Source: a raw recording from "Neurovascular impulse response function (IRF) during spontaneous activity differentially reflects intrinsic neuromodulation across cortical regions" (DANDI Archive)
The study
The authors image the dorsal cortex of awake, head-fixed mice with a wide-field microscope during spontaneous activity, and ask whether coupling between neuronal activity and blood vessels depends on neuromodulation and arousal, and differs across regions.

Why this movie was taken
It is one of many resting recordings, not chosen for an event; no stimulus. Male Thy1-jRGECO1a mouse with GRAB-ACh. Four panels show the same single hemisphere (front up, midline right), brighter meaning more: neuronal calcium (-7.2 to +12.2% dF/F), acetylcholine (-16.4 to +28.8% dF/F), total hemoglobin change (blood volume, -1.3 to +3.4 uM), deoxyhemoglobin change (-7.8 to +3.0 uM). Frames are 0.2 s apart (two 10 Hz frames averaged), 0 to 37.4 s, lightly smoothed, masked, and taken from the half of the run with most variable pupil. Single cells are not resolved; no scale. No motion or bleaching correction was added. Vessel outlines or dimming in the first two panels can be artefacts; ruler-straight lines are not tissue. Pupil is 0.22-0.28 of eye diameter (run median 0.22), larger at about 10-18 s and after 33 s; whisking is modestly raised near 4.5-6 s, 9-16 s and after 31 s.

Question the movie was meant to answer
How do spontaneous calcium, acetylcholine and hemoglobin signals vary over time and across cortex, and how do they relate to each other and to arousal?

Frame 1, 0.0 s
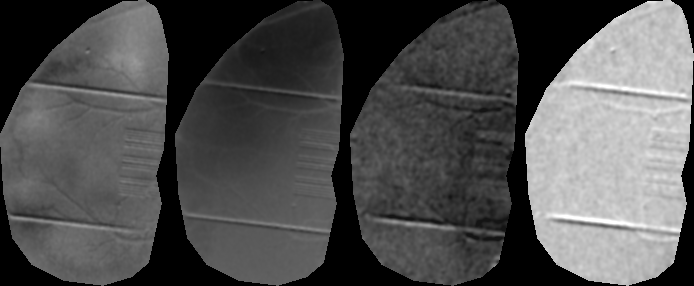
The system is one hemisphere of dorsal cortex in an awake mouse, where neurons, neuromodulatory axons and blood vessels interact. Thy1-driven jRGECO1a reports calcium mainly in pyramidal neurons, pooled over many cell bodies and processes, while GRAB-ACh reports extracellular acetylcholine, released largely by basal forebrain axons. Known from other work, local activity dilates arterioles through neuronal, interneuron and astrocyte signals. About a second later blood volume rises, and because inflow exceeds oxygen use, deoxyhemoglobin falls. Acetylcholine usually rises with arousal, and can change both firing and vessel tone. The recording asks how tightly these signals follow one another, and whether that varies with region and arousal.

Now the cortex is in a quiet, low-acetylcholine state, fitting its small pupil. GRAB-ACh is lowest in frontal and anterior-lateral cortex and higher toward the back, so cholinergic tone is not uniform. Pyramidal neurons are moderately active, with soft calcium patches in medial frontal (probably secondary motor) and lateral (probably somatosensory) cortex. Total hemoglobin is low, lowest near the midline, and deoxyhemoglobin is high almost everywhere, so vessels are probably relatively constricted and oxygen delivery modest. The calcium patches have no blood-volume counterpart yet, perhaps because vessels respond late.

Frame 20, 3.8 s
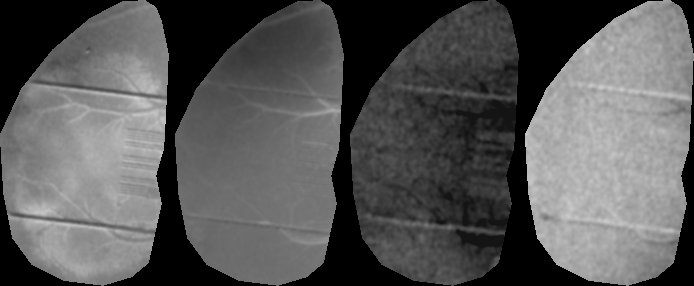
Pyramidal neurons pass from local activity into a broad activation. Calcium first rises along the lateral edge, probably somatosensory cortex, and in an arc into frontal cortex, strongest at about 1-2 s. It fades, and by 3.2 s anterior-lateral cortex falls below its surroundings, probably a brief pause in recurrent firing. By 3.8 s calcium is high across central, medial and posterior cortex.

Acetylcholine stays low, drifting to its minimum near 3 s, so the early patches needed no visible cholinergic surge. From about 3.4 s it rises together with the broad calcium increase; frontal cortex climbs fastest, but from the lowest level, so it is still below the rest. Just before the noted whisking, this probably marks a small arousal shift.

Blood volume shows no clear delayed rise after the lateral activity, which weakens my suggestion that the vessels were merely late. Instead total hemoglobin and deoxyhemoglobin both drop by 3.8 s, total most at midline vessels. The loss is centred on these veins, which brighten in GRAB-ACh as absorption falls, with no strong paired light-dark edges, so brief venous emptying is more likely than sideways movement. In other mice the large draining veins lose blood at the onset of running, before arteries fill (PMC11931294). Movement toward or away from the lens remains possible, and reduced absorption could inflate both fluorescence rises.

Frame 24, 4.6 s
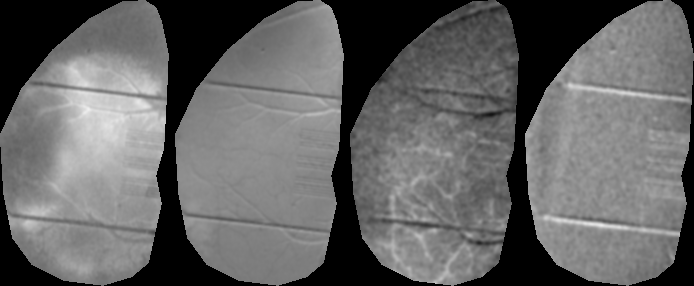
Pial arterioles are now probably dilating. Branching vessels over posterior cortex begin to gain total hemoglobin by about 4.2 s, and by 4.6 s a fine tree stands out up into central cortex, while the larger vessels near the midline, probably veins, stay low. Deoxyhemoglobin has already dropped by 4.2 s, before tissue blood volume rises, and then holds steady. So its first step is not washout by the visible filling; faster flow from dilation upstream, the loss of venous blood or movement could produce it. None of these would easily make one vessel tree brighten progressively.

Pyramidal activity meanwhile shifts: a brief lateral-central focus at 4.0 s, probably somatosensory, gives way to strong calcium in medial central and frontal cortex, probably motor, while lateral cortex quiets. The arterioles brighten mainly where calcium was high earlier, rather than at its present peak, which fits delayed coupling. Acetylcholine keeps rising and frontal cortex largely catches up, leaving a nearly uniform level just as whisking begins. So cholinergic arousal may also contribute to the dilation; this sequence cannot separate the two.

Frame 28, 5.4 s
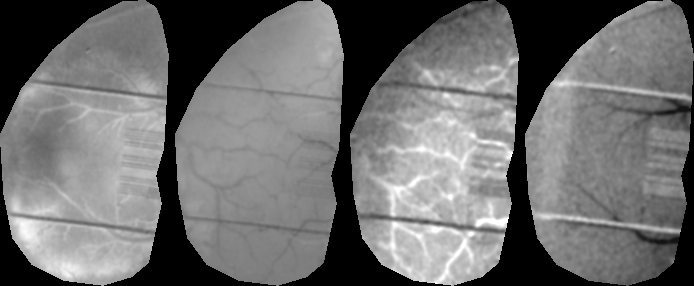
Functional hyperemia now spreads through the arterial network and reaches the veins. The pial arterioles fill further: total hemoglobin climbs steadily along the same branching tree, now extending into frontal cortex, and the tissue between branches brightens too, so smaller vessels are probably filling as well. The gradual rise in fixed branches supports real dilation over movement. The most anterior and anterior-lateral cortex gains little.

From about 5.0 s, different vessels, running to the midline in anterior and posterior cortex, lose deoxyhemoglobin. This supports their identity as draining veins, now receiving better-oxygenated blood, roughly a second after the arterioles began to brighten.

Pyramidal activity is already falling in medial central and frontal cortex while rising posteriorly, probably in visual areas, so blood volume outlasts local firing. Acetylcholine keeps rising and frontal cortex, the lowest at the start, is now slightly the highest, so cholinergic dilation remains possible. Yet the most anterior cortex, with as much acetylcholine as any region, has the smallest blood-volume gain and little calcium rise. The dark arterioles in GRAB-ACh are probably residual hemoglobin absorption, not local loss of acetylcholine.

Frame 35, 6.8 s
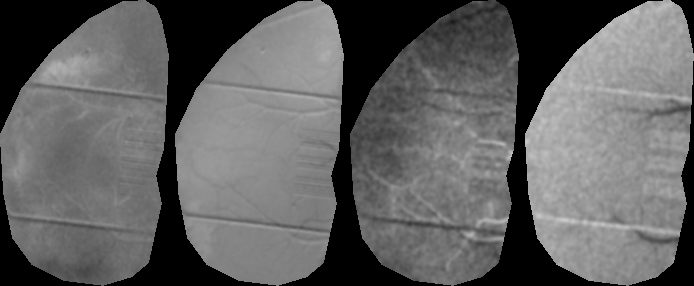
The hyperemia now subsides, probably because the pial arterioles are returning toward resting tone. Their contrast with the tissue peaks at 5.4-5.6 s and then declines steadily, halving by about 6.4 s; posterior branches have nearly vanished by 6.8 s, while central and frontal ones keep about a third. Total hemoglobin is low in frontal and lateral cortex by then. Deoxyhemoglobin climbs across the hemisphere from about 6.0 s, as expected when inflow no longer outpaces oxygen use. Draining veins at the midline remain relatively low in deoxyhemoglobin, probably still clearing oxygenated blood.

Pyramidal neurons in posterior cortex stay active until 6.0 s, then quiet quickly. Blood volume there had already begun to fall, so a fixed local delay does not explain this region well. A new calcium patch grows in anterior-lateral cortex by 6.8 s, where blood volume is still low.

Acetylcholine peaks near 6.0 s, after the arterioles begin to fade, and by 6.8 s has lost about a quarter of its level, most in frontal cortex. So cholinergic tone alone does not sustain dilation, although its withdrawal may hasten the end. Arteriole shadows in GRAB-ACh fade as the blood leaves, supporting hemoglobin absorption as their cause.

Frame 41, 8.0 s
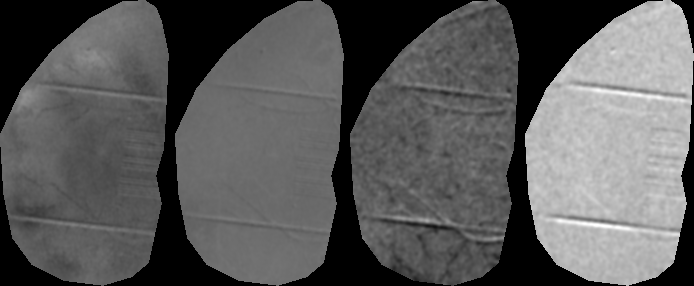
The cortex is settling out of the brief aroused state, with acetylcholine now following the vessels down. GRAB-ACh falls steadily across the whole hemisphere, fitting the end of whisking. Falling blood volume should reduce absorption, so it does not easily explain this dimming. Sensor unbinding can lag release, so acetylcholine itself may have fallen somewhat earlier.

The last filled arteriolar branches fade by 7.8 s, leaving total hemoglobin low and more even. From about 7.6 s posterior branches become darker than the surrounding tissue, below their contrast before the episode, which suggests a mild constriction or undershoot. Deoxyhemoglobin keeps rising, and the draining veins lose their contrast by 7.8 s, probably because the oxygenated blood has cleared.

Pyramidal activity is local again: the anterior-lateral patch shrinks, then becomes diffuse frontal and lateral activity, while posterior cortex dips to about 7.6 s and partly recovers. The patch evokes no distinct focal hyperemia within this second.

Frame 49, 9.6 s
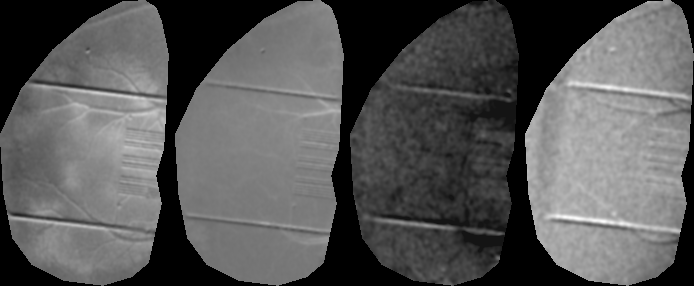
The cortex goes from a low-acetylcholine pause into a second arousal shift, repeating the order seen before 3.8 s. From 8.2 s a lateral calcium patch, probably somatosensory, enlarges until 9.0 s, while pyramidal neurons in anterior-lateral and frontal cortex fall well below their surroundings. This may be withdrawn recurrent drive or inhibition. By 9.4 s the contrast has largely evened out, and by 9.6 s calcium is high in medial central and posterior cortex.

GRAB-ACh keeps falling to about 9.0 s, lowest frontally, then rises across the hemisphere as whisking resumes. The lateral patch therefore grew while acetylcholine declined, whereas the broad activation came with its rise.

Total hemoglobin drifts down steadily from 8.8 s, most at midline veins. Deoxyhemoglobin stays high until 9.4 s and falls sharply by 9.6 s. This repeat favours a behaviour-linked change. The midline veins brighten along their full width in GRAB-ACh at 9.6 s, which fits brief venous emptying better than a sideways shift. Vessels turning bright in the calcium panel suggest that reduced absorption, or some movement, inflates the late calcium rise.

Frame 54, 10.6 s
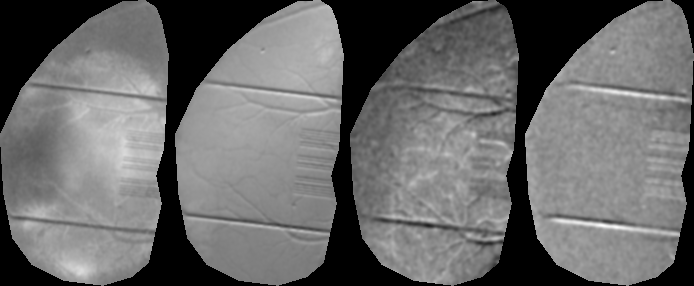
A second wave of functional hyperemia is now starting. Fine pial branches in central and posterior cortex begin to stand out in total hemoglobin at about 10.2 s and brighten through 10.6 s, so arterioles are probably dilating again, roughly a second after broad calcium activity began; frontal branches follow about 0.2 s later. Deoxyhemoglobin falls over the same period, fitting inflow exceeding oxygen use. Total hemoglobin rebounds abruptly in the tissue between 9.8 and 10.0 s, but the midline veins do not refill: they stay below their surroundings through 10.6 s. So the veins probably did lose blood at this arousal onset, with movement perhaps adding to the whole-field step.

Pyramidal neurons peak in a lateral-central focus, probably somatosensory, at about 9.8-10.0 s, joined by medial and frontal activity. Adjacent lateral cortex then falls well below it, and by 10.6 s a posterior patch, probably visual, brightens.

GRAB-ACh climbs steadily, again highest in frontal cortex as late in the first episode. Blood volume stays lower there, so acetylcholine level alone does not predict where vessels fill first.

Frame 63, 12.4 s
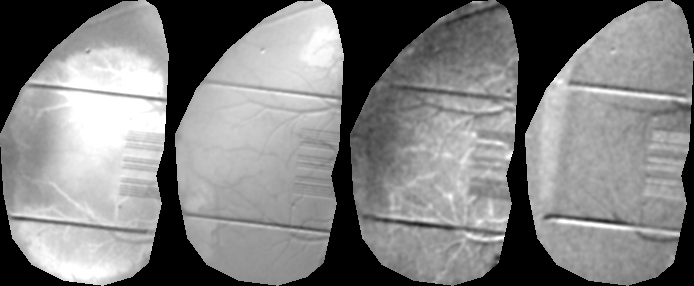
The second hyperemia reaches a first peak and the veins, then relaxes only partly as a stronger neuronal activation begins during sustained whisking. Pial arterioles brighten until about 11.2 s, when midline draining veins begin losing deoxyhemoglobin, again roughly a second after the arterioles started filling. At 11.6 s total hemoglobin drops and deoxyhemoglobin plunges, most near the midline. The arteriolar tree loses only part of its contrast meanwhile, so most of this step is not arteriolar emptying; movement or venous emptying probably exaggerates it, because both signals largely rebound by 12.4 s.

Pyramidal neurons fall quiet frontally and stay quiet laterally until 11.2 s, while a posterior-lateral patch persists. Frontal, medial and central calcium then jumps at 11.6 s, when the deoxyhemoglobin-poor veins also shine in the calcium panel, so reduced absorption inflates it. By 12.4 s, however, calcium is brightest with deoxyhemoglobin largely recovered, so most of this activation, probably motor and posterior cortex, is likely neuronal.

GRAB-ACh dips only briefly at 10.8 s as vessels fill, then climbs by more than half from 11.2 to 12.4 s, most in frontal cortex, with the larger pupil. Arterioles over posterior and central cortex remain partly filled; frontal branches relax most.

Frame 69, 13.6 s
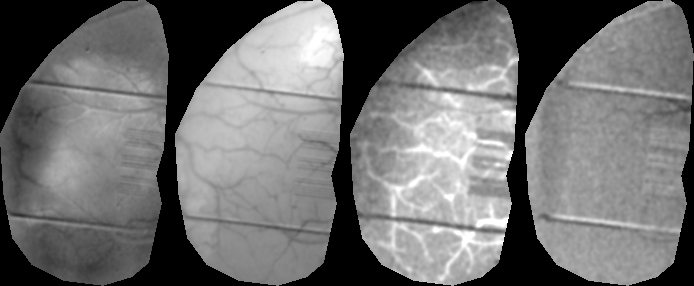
The hyperemia grows again, from arterioles that never fully emptied, to its strongest so far as the activation that probably helped drive it subsides. Pial arterioles fill progressively from posterior into central cortex, and by 13.6 s total hemoglobin outlines thick branches reaching frontal cortex, with the tissue between them brighter too. The most anterior cortex gains much less. This follows the broad calcium peak by about 1-2 s, consistent with delayed dilation.

Pyramidal activity recedes from medial and frontal cortex after 12.6 s and contracts to a lateral-central focus, probably somatosensory, while posterior cortex quiets mainly after 13.2 s. Rising blood absorption may deepen this fall, but would not readily create the remaining focus.

GRAB-ACh rises to a peak near 13.0 s, with a steep front-high gradient that reverses the initial one, and then begins to fall. Darker arteriole shadows show growing absorption, which may contribute to that fall but cannot cause the rise. Sustained cholinergic arousal may therefore reinforce dilation.

Deoxyhemoglobin plunges at 12.8-13.0 s together with a drop in total hemoglobin, and both recover by 13.4 s, although the arteriolar tree keeps brightening throughout. The reversal within half a second, with a straight-edged band at the lateral rim, suggests movement or another artefact rather than washout. Midline veins are still somewhat low in deoxyhemoglobin from the earlier wave, but this contrast is shrinking by 13.6 s, so a new washout is not yet visible.

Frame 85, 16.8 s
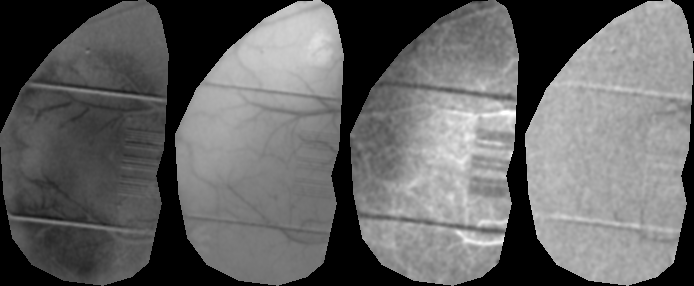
The hyperemia peaks, washes through the veins and slowly wanes as this aroused episode ends. Total hemoglobin is highest around 13.8-14.6 s. Posterior arteriolar branches then lose their blood by about 15 s, whereas central and frontal branches fade only to about half by 15.8 s, so arterioles probably regain tone from back to front. Midline draining veins lose deoxyhemoglobin from 14.2 s, most until about 15.6 s, the washout missing earlier, and are still slightly low at 16.8 s. These veins hold high total hemoglobin then, so blood probably lingers downstream after arterioles narrow.

Pyramidal activity moves meanwhile, from a posterior-lateral focus at 14.2 s to medial frontal and central cortex at 15.2 s, then a posterior patch, probably visual, at 15.8 s. Arterioles fade during this renewed activity, which is followed only by a faint refilling of branches at about 16.4-16.8 s, so local firing alone does not sustain dilation. Calcium then collapses, deepest in central and posterior cortex; growing absorption exaggerates the drop, as veins turn from bright to dark in the calcium panel.

GRAB-ACh dips near 14.0 s and peaks again near 15.8 s, after blood volume, then falls as whisking ends, though the pupil remains larger. High acetylcholine again fails to hold vessels open.

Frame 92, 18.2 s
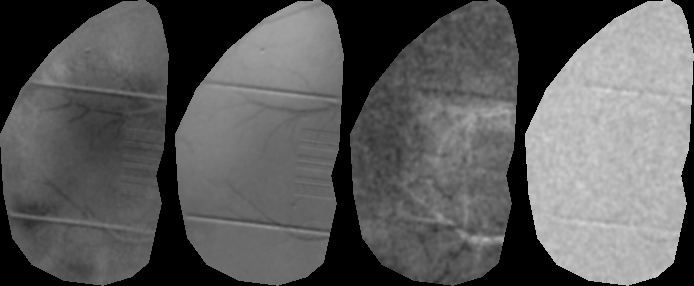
The hemisphere is moving back toward its low-acetylcholine resting state as the prolonged hyperemia drains away. Lateral cortex is already low in blood volume. Medial and central tissue then loses total hemoglobin steadily, and the veins running to the midline stand out longest, so blood is probably emptying through them after arteriolar inflow has fallen. By 18.2 s only thin traces and a posterior midline vein remain. Deoxyhemoglobin rises meanwhile, so the blood being lost must be oxygenated. Veins near the midline stay slightly low in deoxyhemoglobin until about 17.8 s, the tail of the washout.

GRAB-ACh falls throughout, most in frontal cortex, flattening the front-high gradient. Whisking has already ended and the pupil is only beginning to shrink, so the pupil probably trails the fall in cholinergic drive here.

Pyramidal activity stays low in medial central cortex. Posterior cortex recovers briefly at 17.2 s and dips again, while modest anterior-lateral activity returns, with no visible hyperemia there. Dark veins in the calcium panel suggest that absorption deepens the medial low.

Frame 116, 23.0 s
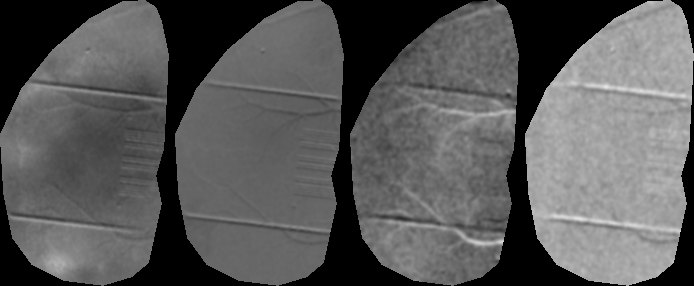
The cortex settles into a quiet, low-acetylcholine state in which local firing and small whole-hemisphere blood-volume swings continue without a clear arteriolar hyperemia. GRAB-ACh falls to nearly uniform low levels around 21.2 s, rises by about 5% dF/F to 22.4 s and slips back, with at most marginal whisking.

Lateral pyramidal neurons, probably somatosensory, repeatedly form a modest calcium patch. Near 21.2 s an arc through frontal and lateral cortex falls silent, resembling the dips before earlier arousal shifts. Lateral firing rebounds by 22.2 s and a posterior patch, probably visual, brightens by 23.0 s, while medial central cortex stays low. The dip is thus followed only by a weak cholinergic rise, without broad activation, so it does not reliably herald arousal.

Tissue total hemoglobin rises by about 0.6-0.9 uM around 19.6 s and again, more slowly, around 22.4 s, then fades within a second. Deoxyhemoglobin falls by 1.5-2 uM with each rise or just after, at about 20 and 22.6-23.0 s, as expected of extra inflow. Because all regions change together, this is a global event rather than a response to one calcium patch. No arteriolar tree fills, and movement may contribute. Between these swings the midline veins are relatively rich in deoxyhemoglobin, and they keep standing out in total hemoglobin, consistent with retained venous blood.

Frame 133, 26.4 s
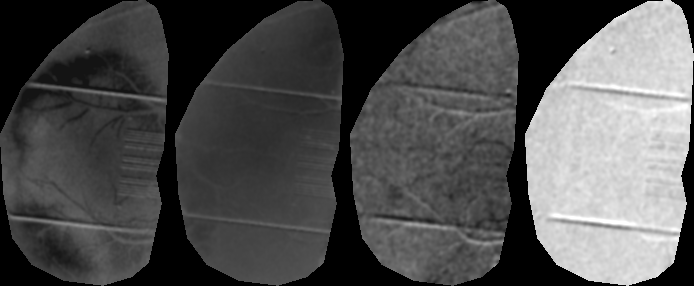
The cortex sinks deeper into its quiet, low-acetylcholine state, where pyramidal neurons swing between local firing and near-silence. Posterior cortex, probably visual, falls silent at 24.8 s, while an arc through lateral and anterior-lateral cortex becomes active around 25.2 s. By 26.4 s much of that arc drops far below central cortex, and posterior-lateral cortex dips again. The sharp regional boundaries do not match the nearly uniform deoxyhemoglobin, so absorption alone cannot explain them; synchronized pauses in recurrent firing, favoured by low cholinergic tone, are more likely.

GRAB-ACh jumps by about 5% dF/F across the hemisphere at 24.2 s, then declines to its lowest in medial frontal and central cortex by 26.4 s, so this brief rise did not develop into broad activation. Total hemoglobin is momentarily low as the jump begins, so reduced absorption may contribute to it.

Blood volume rises modestly afterwards, by about half a micromolar near 24.8 s and most in posterior tissue, but it fades without a clear arteriolar tree. This could be a delayed response to the earlier posterior calcium patch or to the brief cholinergic pulse. Deoxyhemoglobin dips at 24.8-25.4 s but ends high, consistent with reduced inflow. Brief whole-hemisphere hemoglobin shifts may partly reflect movement.

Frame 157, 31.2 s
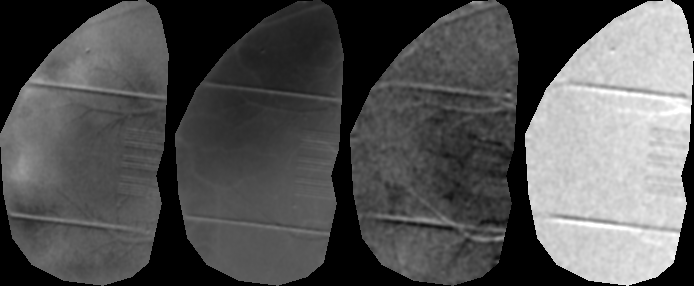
Cortical neurons pass through recurring, shifting silences and return to local firing, with only a weak acetylcholine pulse. Anterior-lateral and frontal cortex recover partly at 26.8 s, fall silent again at 27.0-27.2 s, and the pause reaches medial cortex by 27.6 s; medial frontal neurons, probably secondary motor, flash briefly beside it at 27.2 s. A lateral focus, probably somatosensory, fires at 26.6 and 27.6 s between the pauses. By 28.0 s medial cortex has recovered and silence occupies anterior-lateral cortex and the lateral edge; by 28.8 s only remnants persist. Lateral neurons then rebound into a broad patch at 29.6 s, dim, and partly return by 31.2 s. This supports repeated pauses in recurrent firing that change place; total hemoglobin shows no matching moving patch.

GRAB-ACh rises by about 6% dF/F between 27.8 and 28.2 s, roughly a third of the rise at an arousal shift, then falls most in frontal cortex, restoring the front-low gradient of the start. The lateral rebound at 29.6 s comes during this decline, so it needed no cholinergic surge of its own.

Posterior tissue gains some blood around 28.6-29.6 s, perhaps following its renewed firing at 27.2 s or the acetylcholine pulse, with deoxyhemoglobin modestly lower. No arteriolar tree fills, and the strong lateral patch evokes no comparable hyperemia. By 31.2 s medial-central blood volume is low and deoxyhemoglobin high again, suggesting reduced inflow.

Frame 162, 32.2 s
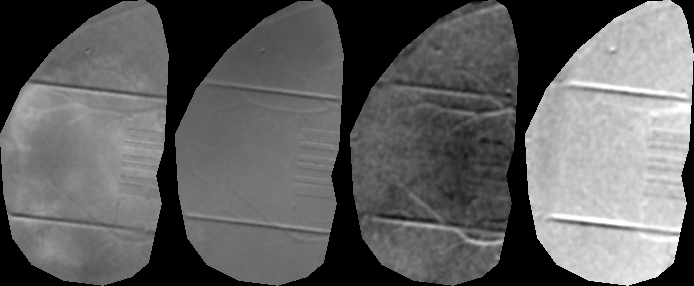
The cortex leaves its quiet state in a new arousal shift, led this time by acetylcholine. GRAB-ACh begins rising by about 31.4-31.6 s and climbs steadily, fastest in frontal cortex, so the front-low gradient is nearly gone by 32.2 s. This fits basal forebrain axons releasing acetylcholine as whisking resumes, before the noted pupil enlargement.

Pyramidal activity is still local at first. The lateral focus, probably somatosensory, shifts forward to peak in anterior-lateral cortex at 31.8 s, alongside a brief medial frontal patch, while cortex between them stays low. Calcium then rises across central and posterior cortex at 32.2 s, but the vessels flip from dark to bright in the same step, so movement or reduced absorption inflates this rise.

Tissue total hemoglobin hardly changes, while the midline veins begin to swell at 32.2 s. Deoxyhemoglobin begins falling, most laterally. No arteriolar tree fills yet, so hyperemia has not visibly begun, as at the start of the earlier episodes.

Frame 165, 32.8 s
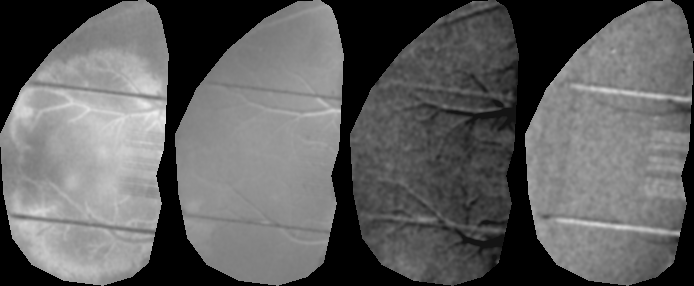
The arousal shift becomes a broad cortical activation, while hyperemia has not yet visibly begun. Pyramidal neurons fire first in a strong posterior-lateral focus at 32.4 s, then also in lateral and anterior-lateral patches at 32.6 s. By 32.8 s activity fills central and medial cortex and part of medial frontal cortex, probably motor, ending at a distinct front beyond which the most anterior cortex stays quiet. The posterior-lateral focus appears while vessels are dark, so recruitment is probably neuronal; bright vessels at 32.8 s mean reduced absorption or movement inflates the final jump.

GRAB-ACh keeps rising across the hemisphere, now nearly uniform, so acetylcholine release and recruitment grow together after the earlier cholinergic lead.

Deoxyhemoglobin falls from 32.6 s and plunges at 32.8 s. Midline veins first swell, until 32.4 s, and then lose total hemoglobin abruptly, brightening in GRAB-ACh as absorption falls. Arterioles have not filled, so this is not functional washout. The loss lies mainly along the centre of the veins, so they probably do empty, as large draining veins do when other mice start to run (PMC11931294), perhaps because intracranial pressure rises with body movement. Weaker paired light-dark edges and the 0.2 s step show that some movement adds to it.

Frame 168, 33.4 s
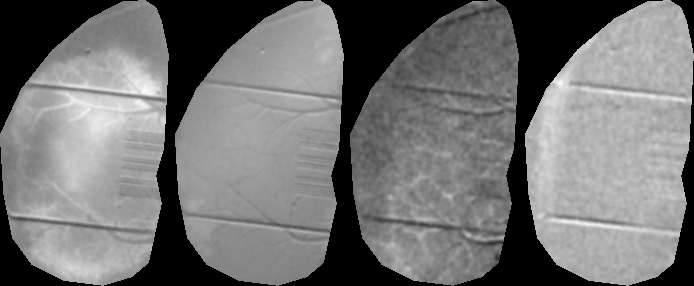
A third arousal-linked hyperemia is probably beginning in posterior and central cortex, as pyramidal activation peaks and starts to recede. By 33.4 s a fine branching network gains total hemoglobin there, probably pial arterioles dilating about a second after the posterior-lateral calcium focus. Anterior and lateral cortex lag, as in earlier episodes.

Pyramidal neurons concentrate in a lateral-central focus at 33.0 s, probably somatosensory; activity broadens toward the midline by 33.2 s and softens by 33.4 s, while medial frontal cortex stays active and lateral cortex quiets. Calcium stays strong at 33.2 s although both hemoglobin signals are recovering, so much of this activation is neuronal.

GRAB-ACh keeps rising, with frontal cortex again becoming the highest, so cholinergic dilation remains possible.

Tissue total hemoglobin and deoxyhemoglobin rebound within about 0.4 s, faster than oxygenation should reverse, so movement or another whole-field effect probably contributed to the earlier plunge. The midline veins, however, stay poorer in blood than the tissue beside them at 33.4 s, so they have probably not yet refilled. The rebound hides any oxygenation response; no venous washout is visible yet.

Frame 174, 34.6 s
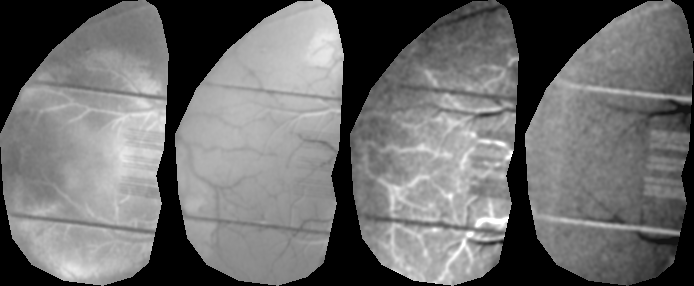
Functional hyperemia is now well established and has probably begun to reach the veins. Pial arterioles fill quickly from 33.6 to 34.2 s, as total hemoglobin rises along the posterior and central tree and then, about 0.2 s later, in medial frontal branches; the most anterior cortex hardly fills.

Deoxyhemoglobin falls abruptly at 34.4 s, most in midline draining veins and nearby tissue, and stays low at 34.6 s. The delay of about a second fits washout by oxygenated blood, but some midline veins lose total hemoglobin in the same step, so movement or venous emptying probably exaggerates it.

Pyramidal activity in the lateral-central focus subsides by 33.8 s, leaving lateral cortex low while medial central cortex stays active. Posterior cortex, probably visual, brightens from 34.2 s. Vessels therefore fill as much of the earlier firing recedes.

GRAB-ACh rises further, most frontally, despite darkening arteriole shadows, so cholinergic arousal may reinforce dilation.

